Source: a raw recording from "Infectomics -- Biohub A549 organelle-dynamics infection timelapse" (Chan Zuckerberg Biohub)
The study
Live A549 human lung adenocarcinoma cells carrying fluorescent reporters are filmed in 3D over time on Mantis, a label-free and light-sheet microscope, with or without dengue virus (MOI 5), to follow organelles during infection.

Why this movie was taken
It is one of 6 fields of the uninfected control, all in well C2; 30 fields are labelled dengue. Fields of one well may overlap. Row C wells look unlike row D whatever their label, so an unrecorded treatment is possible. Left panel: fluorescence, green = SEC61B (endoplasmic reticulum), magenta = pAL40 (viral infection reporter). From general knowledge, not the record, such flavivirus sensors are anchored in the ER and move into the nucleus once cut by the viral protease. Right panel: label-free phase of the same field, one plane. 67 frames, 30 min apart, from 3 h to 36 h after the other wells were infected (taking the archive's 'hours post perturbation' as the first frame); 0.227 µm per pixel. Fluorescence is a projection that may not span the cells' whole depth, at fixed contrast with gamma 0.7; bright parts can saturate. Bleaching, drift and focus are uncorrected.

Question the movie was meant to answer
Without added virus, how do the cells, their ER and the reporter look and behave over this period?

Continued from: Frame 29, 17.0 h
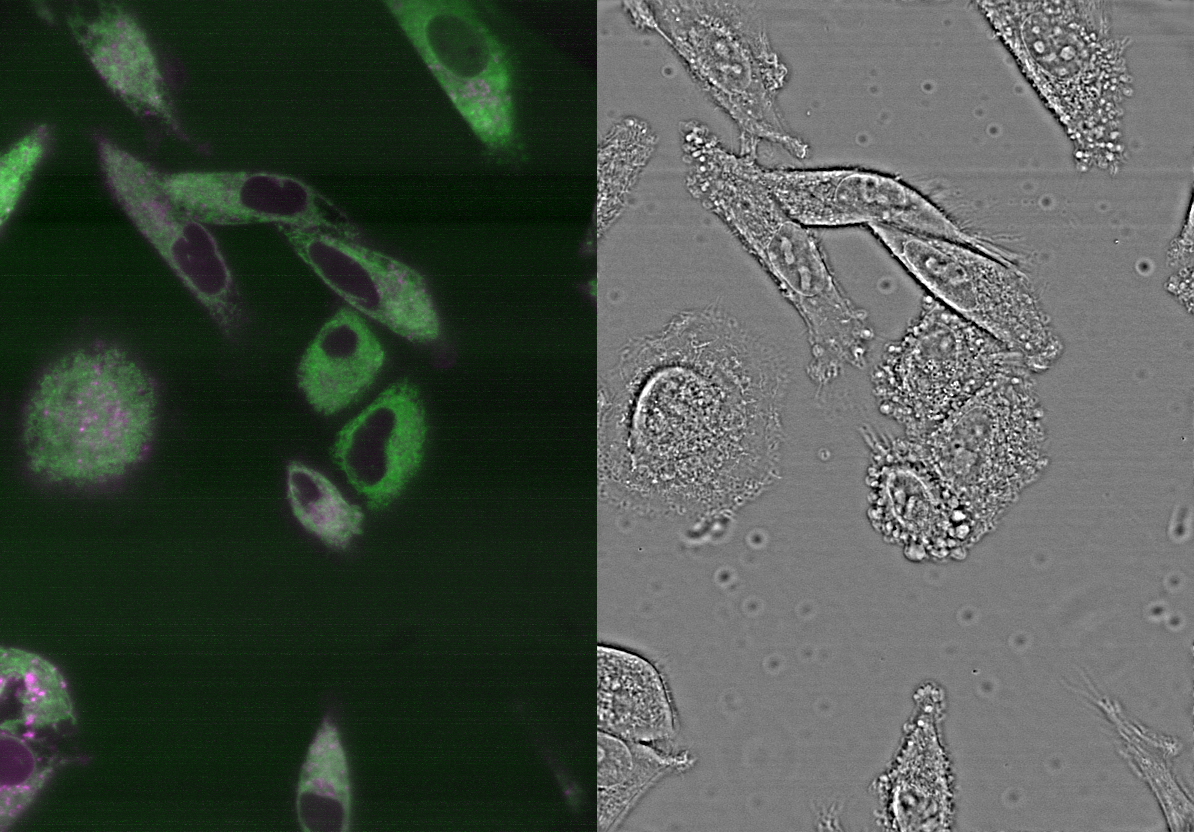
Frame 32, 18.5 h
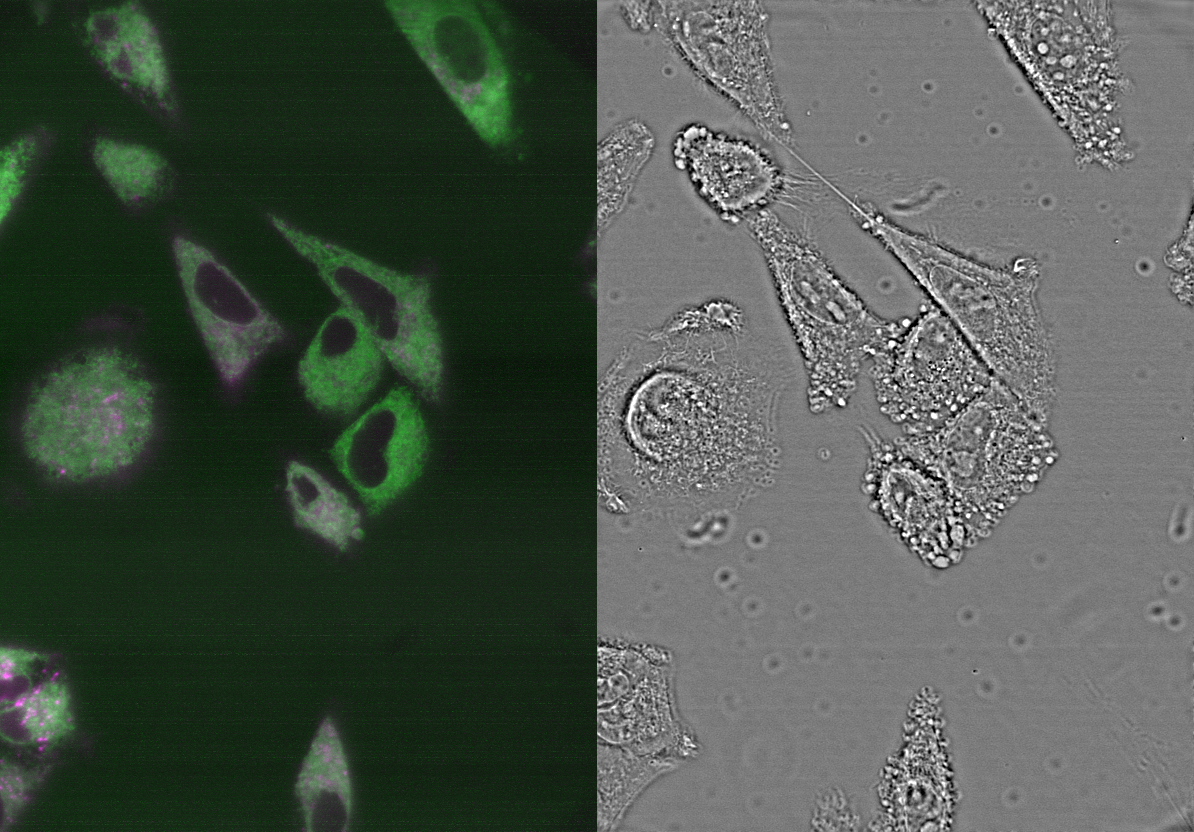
The reporter-rich cell has divided. At 17.5 h two blebbing bodies with condensed, rimless ER lay either side of a dark gap; by 18 h small nuclei were re-forming, and at 18.5 h two SEC61B-rimmed nuclei sit side by side in flattened daughters, with reporter puncta between and around them. As in the first division, respreading took about an hour.

The upper of the two formerly side-by-side cells has collapsed its front and broken contact. By 17.5 h its tip was a smooth, retracted edge with fibres left ahead. By 18.5 h it was compact and blebbing, with condensed ER and no clear nuclear rim. Mitotic entry is possible, but no ER-free chromosome area shows, and the nucleus may simply lie outside the imaged depth.

Its partner has spread beside the first daughters into a triangular shape. A taut phase thread, without visible SEC61B, now joins its drawn-out tail to the cell above, probably a membrane tether.

The upper spindle-cell daughter drew in its long rear and met the upper first daughter. ER filled its front, while its nuclear notch smoothed as early as 17.5 h. Nuclear reporter signal shows no clear rise.

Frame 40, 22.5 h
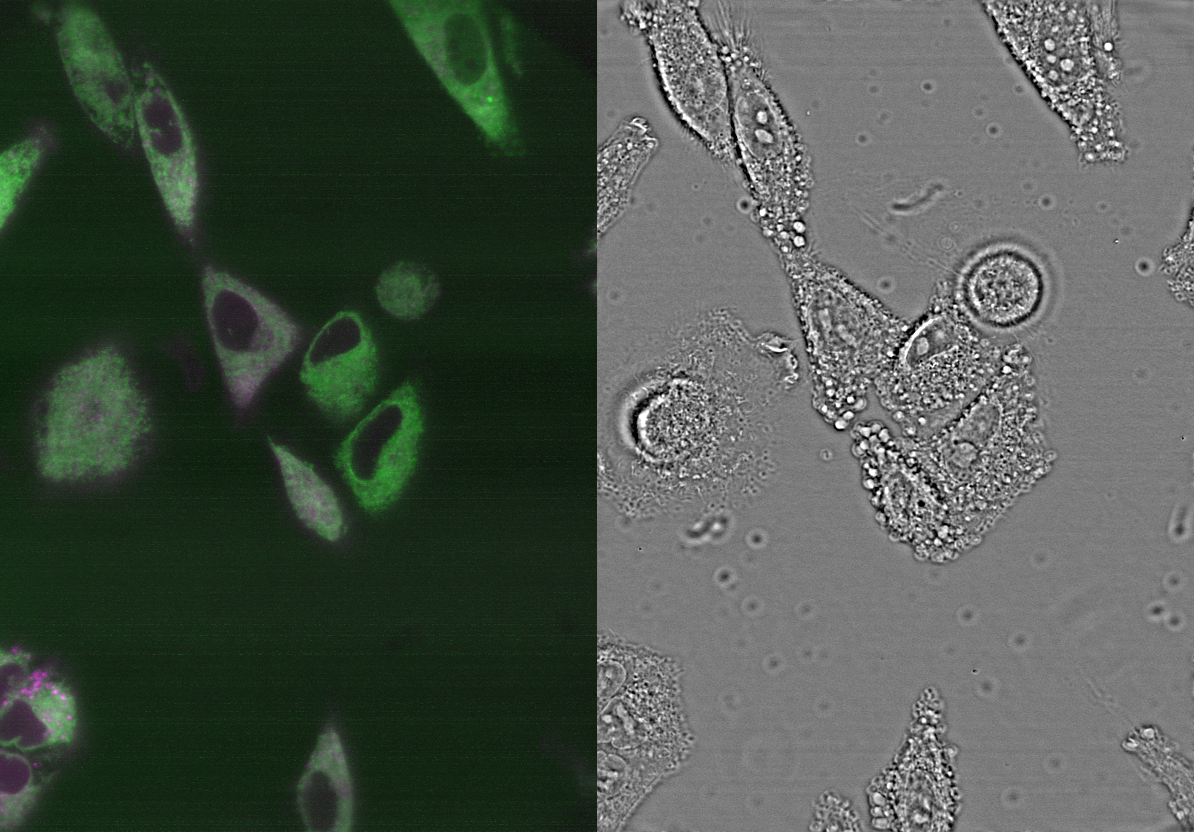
The triangular cell has rounded up, most likely for mitosis. It stayed spread through 21 h, with brief SEC61B strands across its nucleus, then by 21.5 h became a smooth, strongly refracting sphere, leaving retraction fibres. Its ER is now an even, dim disc without a nuclear rim, as expected if the body has lifted out of the imaged depth. Smoothness argues against apoptotic blebbing, but no chromosomes or furrow are visible, and detachment remains possible. Its thread to the cell above had already gone by 20 h.

The compact, blebbing cell instead respread around a single SEC61B-rimmed nucleus that reappeared by 20 h, so mitotic entry at 18.5 h can be dropped. It now lies against the cell above, which elongated and reached the upper spindle-cell daughter by 22 h.

The reporter-rich cell's daughters stay flat and adjacent, with puncta gathering at one edge. The neighbour below them contracted and blebbed at 20 h, then flattened by 20.5 h; its nucleus lay out of view, so division is possible but unproven. The upper first daughter's nucleus widened again before its neighbour rounded, supporting an earlier tilt rather than shrinkage. Nuclear reporter signal shows no clear rise.

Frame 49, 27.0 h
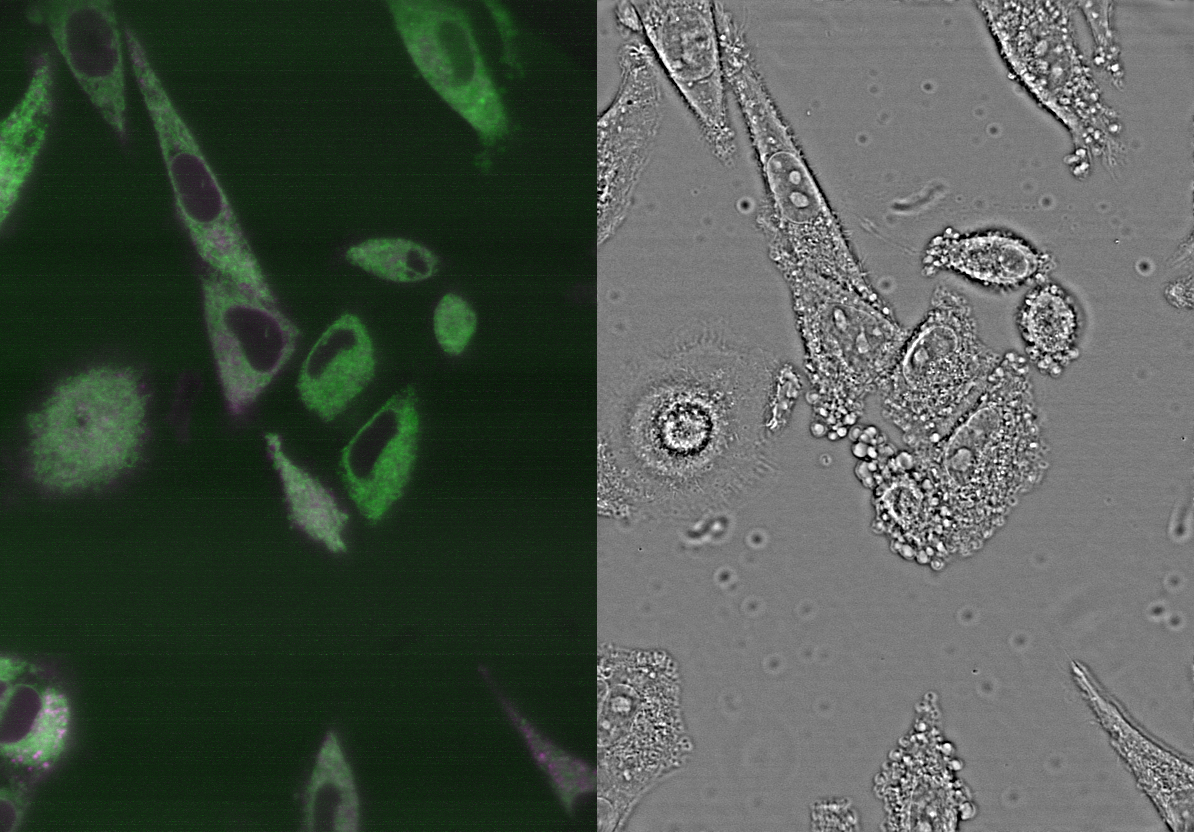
The rounded triangular cell has divided, so mitosis is supported and detachment can be dropped. By 23 h the smooth sphere had become a heavily blebbing pair of ER masses, and by 23.5 h two compact daughters lay side by side. One has since elongated around a SEC61B-rimmed nucleus. Its sister showed a rimmed nucleus at 24 h, but remains rounded and at 27 h has no clear rim, probably because the nucleus has left the imaged depth. Respreading again lags, as in the spindle cell's lower daughter, which still blebs about 15 h on.

The elongated cell that had reached the upper spindle-cell daughter advanced along its flank, with ER and then the nucleus following. In that daughter, a reporter-rich patch appeared beside the nucleus by 23 h, and the nuclear notch later shifted sides, probably as the nucleus turned against the centrosome-Golgi region.

A newcomer at the lower corner extended a long process rich in reporter but poor in SEC61B. It followed retraction fibres left by a cell that had withdrawn there by 18.5 h, so it may be the same cell returning. Nuclear reporter signal shows no clear rise, even after this further division.

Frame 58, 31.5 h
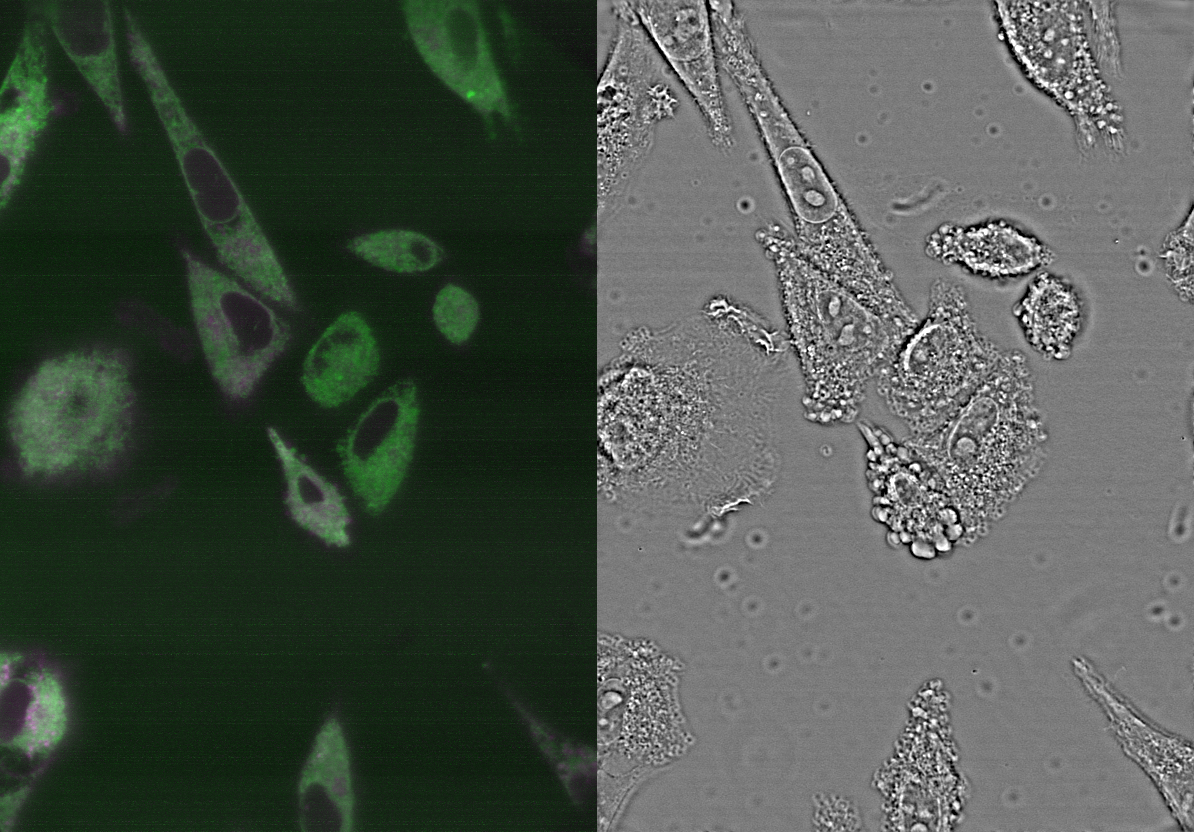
The cells have moved from travel to local remodelling. The upper spindle-cell daughter grew a pointed arm back along the elongated cell, which slid a little farther down its flank. Its nucleus stayed notched around the reporter-rich patch, supporting a lasting centrosome-Golgi indentation.

The lower spindle-cell daughter still blebs about 20 h after division, but an ER-free nuclear area re-emerged by about 30 h, so its nucleus probably settled back into the imaged depth. In the upper first daughter the reverse occurs: its nuclear area narrowed to a crescent and ER strands now cross it. The triangular cell's daughters also remain compact. The elongated one's nucleus disappeared and returned without division, again suggesting changes in height.

The round cell stayed in place while ruffles appeared on different sides of its broad lamella, carrying reporter with little SEC61B. In the upper-corner cell, a SEC61B-rich spot, seen intermittently and at changing sites since 21.5 h, stood out again, possibly a mobile ER whorl or aggregate.

The newcomer's process dimmed while phase kept its shape, so retraction is unlikely; depth or bleaching may explain this. Nuclear reporter signal shows no clear general rise.

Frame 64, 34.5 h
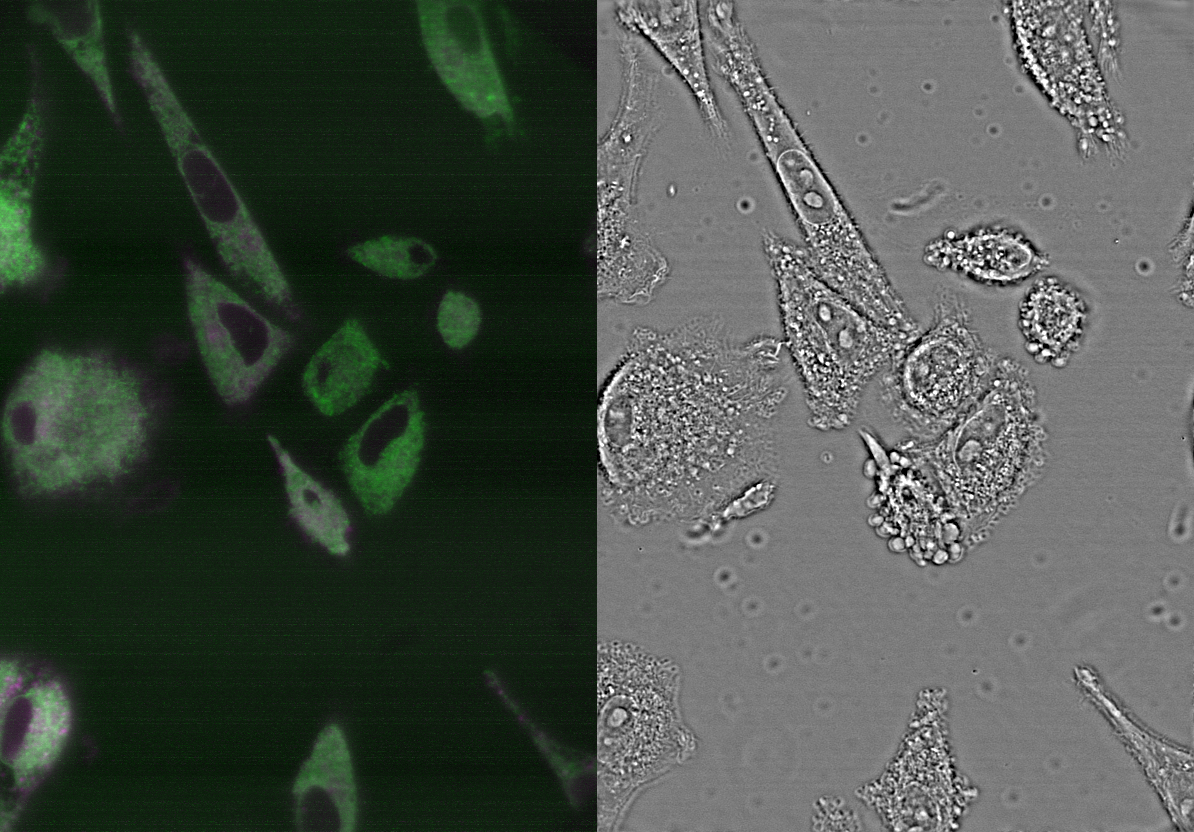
The round cell has flattened its raised central body into a broad granular sheet, bringing its nucleus into the imaged depth. At 32–33 h, phase showed a compact dome while SEC61B formed a nearly solid disc. Small ER-free gaps appeared by 33.5 h, and by 34.5 h one large, off-centre oval with nucleus-like reporter signal matches the nuclear edge in phase. This strengthens the earlier nuclear-tip reading over a vacuole.

The cell at the upper side edge advanced toward it behind a ruffled lamella. Dense ER moved forward, while a sparse meshwork remained in the drawn-out rear.

A SEC61B-positive fragment, at different sites from 33 to 34 h, is probably drifting debris from a dying or torn cell outside the field.

The newcomer's process brightened again, so depth explains its dimming better than bleaching. The upper-corner cell's SEC61B-rich spot no longer stands out, leaving its stability uncertain. Nuclear reporter signal shows no clear general rise.

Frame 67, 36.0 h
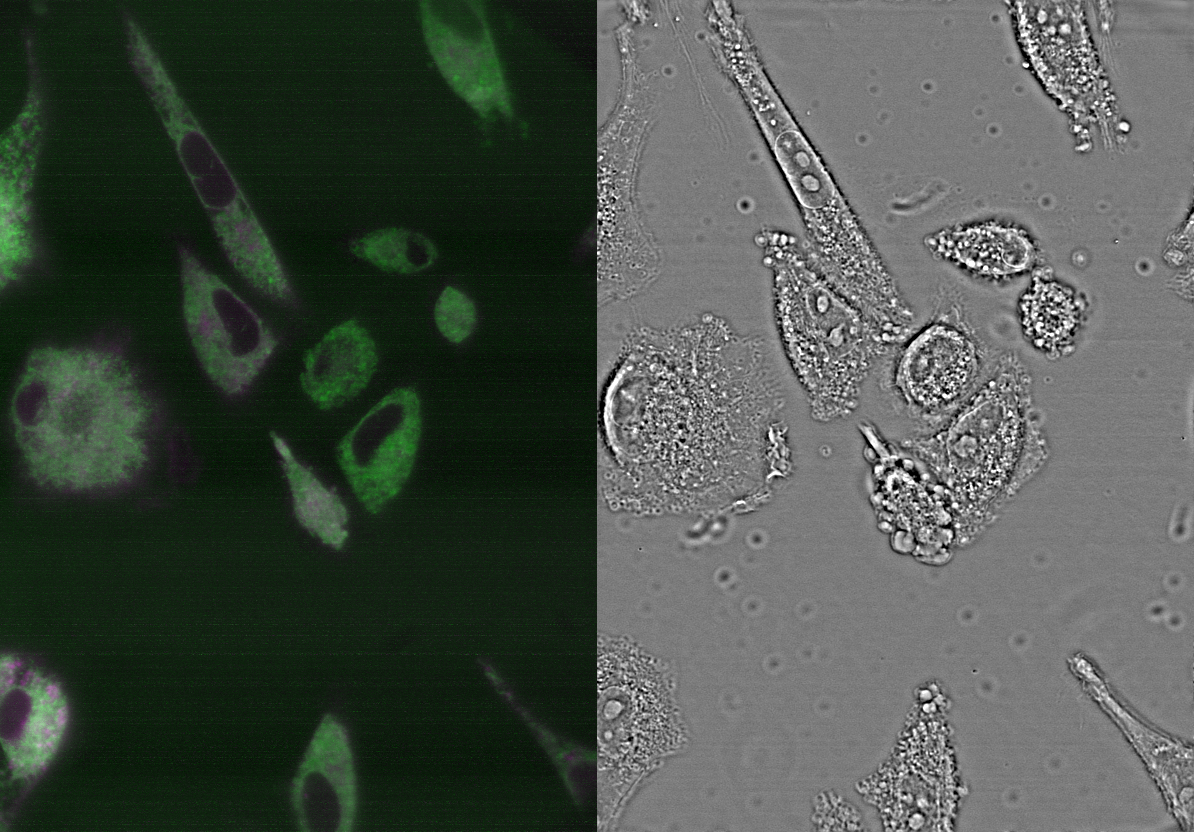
The uninfected cells finish the movie motile, with ER that still looks continuous. The round cell keeps probing on different sides: its ruffles moved around the margin and ended on the edge facing the other cells, again carrying reporter with little SEC61B. Its off-centre nucleus regained a clear SEC61B rim by 36 h. A second ER-poor gap opened centrally, deepest at 35.5 h, then partly filled. Without a matching phase outline, this is more likely a centrosome-Golgi zone or the imaged depth crossing an ER-poor region than a second nucleus.

The upper-corner cell withdrew within the last half hour, leaving retraction fibres. The upper first daughter rounded centrally in phase, while ER still hazes over its nucleus as it has for several hours. A lifted nucleus is likely, and mitotic entry is unproven. The lower spindle-cell daughter still blebs about a day after division, so its respreading is clearly impaired.

Reporter puncta clustered more distinctly in the visible reporter-rich daughter. Across 33 h, nuclear reporter fell about fourfold, roughly in step with the cytoplasm, and stayed below it, so division, migration and blebbing changed ER and nuclear shape without an infection-like reporter shift.

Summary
These uninfected A549 cells continually rebuilt their ER around cell shape. SEC61B marked a continuous-looking network and nuclear envelope: spread cells showed lacy or stranded ER, while contracted cells packed it densely. In migrating cells, ruffles advanced first and ER followed, as when the upper paired cell left its partner (5.5–7.5 h) and later turned toward other cells (12.5–15.5 h).

At least five cells divided: the SEC61B-rich cell (4–5 h), the spindle-shaped cell (10–11.5 h), the neighbour at the upper edge (12–13 h, partly out of view), the reporter-rich cell (17–18.5 h) and the triangular cell (21.5–23.5 h). The lower-edge cell probably did too (14.5–15.5 h). Daughters inherited ER and regained SEC61B-rimmed nuclei. Recovery varied: some flattened within an hour, but the lower spindle-cell daughter was still blebbing at 36 h.

The reporter overlapped the ER, occupied ruffles and formed mobile puncta; one spot stayed within the spindle-shaped cell's nuclear outline for hours. Nuclear signal fell about fourfold over 33 h, roughly with the cytoplasm, probably mainly through bleaching. A neighbouring field of this well faded similarly.

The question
The movie answers this partly. Without added virus, cells migrate, divide and bleb while their ER reorganises reversibly. Nuclear reporter stays below the surrounding cytoplasm throughout (ratio about 0.6 early, 0.45 late), even after repeated divisions. In one dengue field from row D the typical ratio passes 1 by 12.5 h and exceeds 3 by 36 h, so the reporter can respond. In published work a similar ER-anchored sensor moved into nuclei from about 8 h of dengue infection and not in mock cells (PMC9640912).

One comparison limits this control. A dengue-labelled field in row C also shows no nuclear shift (ratio about 0.5 falling to 0.3). The row's unrecorded difference could therefore block infection or the response, and this movie alone cannot credit its negative result to lack of virus. Other limits are one small field, fading, and nuclei leaving the imaged depth. Blebbing and contraction alone cannot indicate infection.

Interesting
1. Some cells recover poorly after division. The lower spindle-cell daughter blebbed for about 24 h, and the triangular cell's daughters remained compact at 36 h. Neither first daughter visibly redivided in 31 h, although A549 cells commonly double in about a day. Light damage, crowding or treatment might slow adhesion and cycling. The observation is firm, the cause unknown. Compare unilluminated wells, using cell-cycle and DNA-damage markers.

2. Reporter repeatedly entered ruffles before SEC61B, and its nuclear signal left the mitotic chromosome area and returned in new nuclei (10.5–11.5 h). Some fluorescence may be soluble or at the plasma membrane, raising baseline. I am fairly confident of a non-ER pool, less so of its nature. Test with photobleaching, fractionation, blots for cleavage and reporter-free cells.

3. Nuclei often notched beside ER-rich or reporter-rich zones, then smoothed. Centrosome-Golgi positioning and cytoskeletal force may shape them; confidence is moderate, since packed ER alone failed to predict notching. Label centrosomes, Golgi and lamins, then perturb microtubules or myosin.

